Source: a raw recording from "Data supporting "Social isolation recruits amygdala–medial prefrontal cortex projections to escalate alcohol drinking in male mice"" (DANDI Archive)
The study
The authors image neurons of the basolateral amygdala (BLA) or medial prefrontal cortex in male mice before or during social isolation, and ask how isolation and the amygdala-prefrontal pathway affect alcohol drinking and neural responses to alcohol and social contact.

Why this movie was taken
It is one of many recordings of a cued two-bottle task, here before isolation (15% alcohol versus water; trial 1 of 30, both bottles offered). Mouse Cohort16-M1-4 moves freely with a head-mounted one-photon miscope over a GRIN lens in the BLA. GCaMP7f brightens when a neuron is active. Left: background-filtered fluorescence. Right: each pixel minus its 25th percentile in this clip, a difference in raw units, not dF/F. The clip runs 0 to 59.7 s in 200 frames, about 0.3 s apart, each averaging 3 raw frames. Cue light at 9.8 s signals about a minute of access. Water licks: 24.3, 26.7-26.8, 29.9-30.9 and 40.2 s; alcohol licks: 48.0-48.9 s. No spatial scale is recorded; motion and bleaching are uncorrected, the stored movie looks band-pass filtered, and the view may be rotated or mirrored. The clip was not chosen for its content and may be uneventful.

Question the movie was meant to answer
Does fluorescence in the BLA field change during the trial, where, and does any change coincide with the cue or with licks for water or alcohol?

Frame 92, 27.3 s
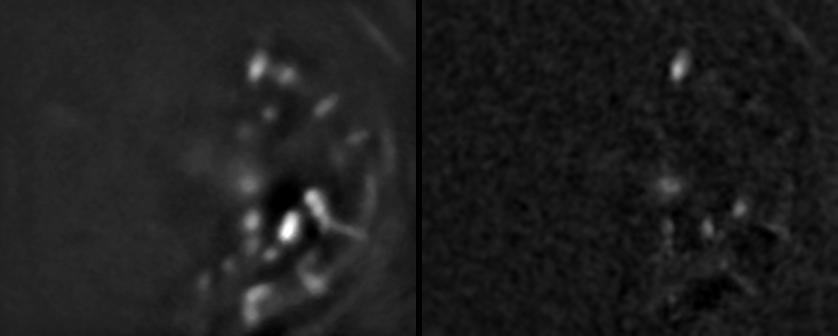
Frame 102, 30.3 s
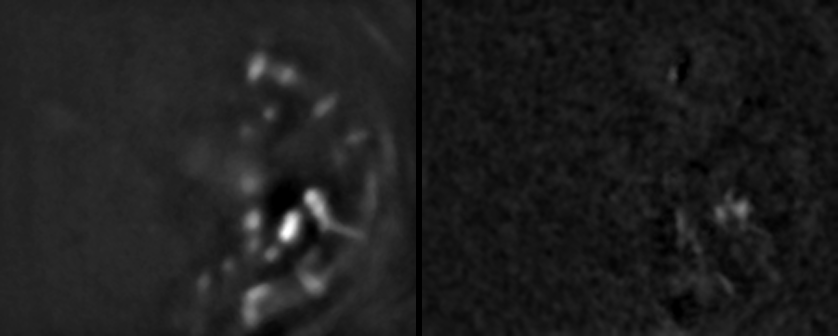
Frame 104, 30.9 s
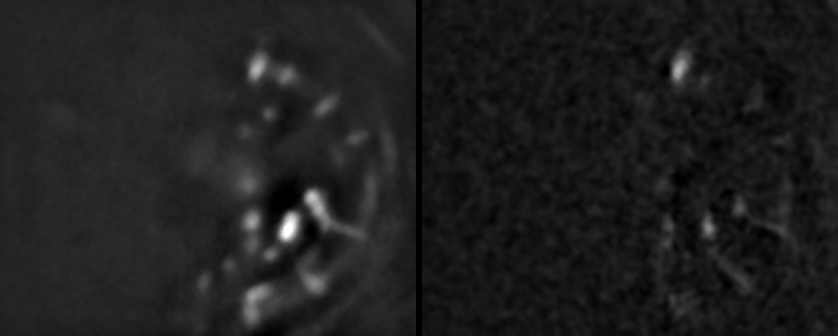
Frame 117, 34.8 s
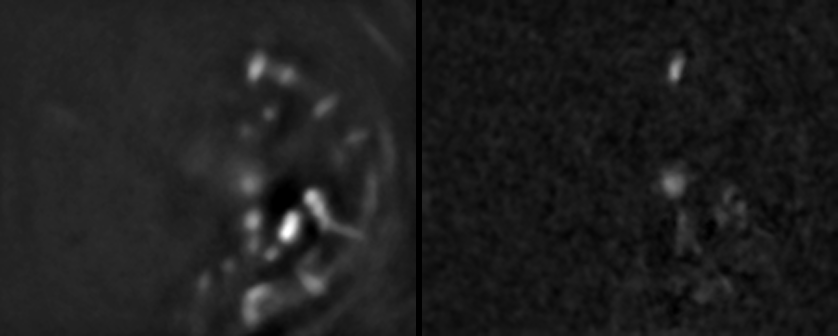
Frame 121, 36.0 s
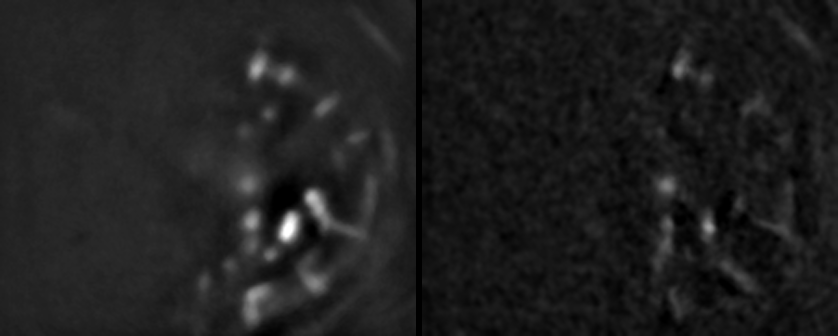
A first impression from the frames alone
A spot that is raised mainly around the early water licks and stays at baseline during alcohol licking. Seen: the spot is at baseline through the 24.3 s water lick, jumps in the next 0.3 s frame, and stays above its earlier level through the 26.7 s lick and the 29.9-30.9 s bout. It is clear at 25.5, 27.0 and 30.6 s, when few tissue edges are displaced, and it fades by about 37 s. It does not respond clearly at the 40.2 s water lick or during alcohol licking. Inference: a small cell, or part of the elongated neuron, may signal first contact, drinking at that spout, or early access. The missing response at 40.2 s argues against a fixed water-lick response, but would fit adaptation or novelty on trial 1. There is only one onset, so chance is possible.

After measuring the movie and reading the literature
One amygdala cell flashes after first water lick
In one mouse, a small spot that is probably a nerve cell brightened abruptly once, within about half a second of the first recorded water lick of the trial, and faded over about ten seconds without a secure new response at later licks, but two other cells had already risen before that lick and one event cannot show that licking was the cause.

The test that would settle this cannot be run: no other trial of this mouse is available, and spout approaches are not recorded. Across the active cells of the field, onsets do not follow bout starts more than chance (1 hit of 14, p about 0.62).

The spot itself is real. It is at baseline in the frame containing the first recorded water lick (24.3 s) and in the next frame jumps by about 20 display units, more than ten times the noise. Simulated shifts up to 3 pixels, blur or gain changes do not produce more than a small fraction of it, whereas an injected spot is recovered exactly. This is most simply a calcium event in one small cell or a compact part of the elongated neuron. Depth movement was not simulated. Each displayed frame averages three raw frames, so the onset is known only to about 0.3 s; averaging could hide the order of lick and rise at finer scale but could not create the step. The band-pass filtering and percentile subtraction of the right panel do not create it either, since it is in the left panel too.

The first reader's account of what follows needs correcting. There is one onset, then one decay of about 11 s. At 26.7 s any addition is within about one unit of the decay. The bump at 29.9-30.9 s is brief, its image resembles the onset poorly, and similar blips occur at 33.3, 36.6 and 53.4 s with no lick. Their origin is unresolved. No clear response at the 40.2 s water lick or during alcohol licking is confirmed. The decay is slow, but other cells here are slow too.

The cause is untested. For this spot alone, a random onset would fall within 0.6 s after a bout start about 6% of the time, before allowing for having picked it afterwards. Against a lick trigger, two other cells rose together at 23.7 s, 0.6 s before the lick, so approach or arousal may have come first. In four movies from other mice no cell was specific to the first water lick; two had cells rising near it that also rose without one. Novelty is a weak account because the mice were already trained.

The source paper already reports BLA cells selective for water, alcohol, licking or non-task events, and earlier imaging found water-excited BLA cells that become fewer when water is expected. What remains new is a single event at a single lick, which the paper's bout rule would leave out. Claimed here: one cell, one event, cause unknown.

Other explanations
1) Coincidence with spontaneous activity, about 40%. For: 14 post-cue onsets in three active cells; with shifted lick times at least one falls within 0.6 s after a bout start in 62% of cases. Against: this spot had a single firm onset, for which the chance is 4.8% for water starts, 6% for all starts and 1.2% for the first water lick, all before allowing for choosing the spot afterwards.
2) Approach, arrival or posture, about 20%. For: the two other cells rising at 23.7 s; the left cell has onsets within 1.5 s before 3 of 5 bout starts (post hoc, p about 0.10); a cell in rec_16131757 rises before a lick. Against: not significant, behaviour not stored, and the spot itself rises later, after the lick.
3) Motion, focus or other non-calcium change, about 5% for the main step. In-plane motion and simple blur fail by simulation. True tissue movement in depth, bringing in other structure, was not simulated. The small blips are unresolved: their images show the outline of the elongated neuron, which suggests displacement, but simulated shifts do not give fits of that size.
4) First-contact novelty or adaptation: part of the 35% above; one missed response at 40.2 s does not show it.

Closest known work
Nearest: PMC13633117 (opened; source): water-selective, licking and non-task BLA cells in this same task. What is left as new is only one cell's single event at a first lick that the paper's bout rule would leave out.
PMC6281657 (opened): BLA GCaMP6f through GRIN lenses; 47.2% of US-responsive cells excited by water but not air puff; fewer US-excited cells once the US was expected. Differs: head-fixed, delivered water, many trials.
PMC9638002 (opened): rat BLA units with abrupt onset and slow decay at natural events, some outlasting them by minutes. Differs: electrophysiology, minutes, not licks.
PMC7529459 (opened): bulk BLA principal-cell signal follows reward retrieval, later the cue. Differs: photometry.
PMC11033178 (opened): CeA neurons modulated by the first alcohol lick after port entry, rats. Differs: nucleus, species, fluid.
PMC11316773 (opened): BLA miniscope imaging in free feeding, tied to food proximity.
PMC13483781 (opened; preprint, about 2,000 characters of text, no match).

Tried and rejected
In-plane motion, blur and gain as cause of the main step: rejected by registration, local fit and simulation. Duplicate frames and saturation: rejected. Secure added response at 26.7 or 29.9 s: not supported. Onsets after bout starts across cells: no excess (p about 0.62). Left-cell onsets before bout starts: 3 of 5, p about 0.10, not established. Slow decay as proof of persistent firing: not supported. First-lick cell in other mice: 0 of 4 movies. Simple displacement as the cause of the brief blips: suggested by images, not reproduced by simulation, left open.

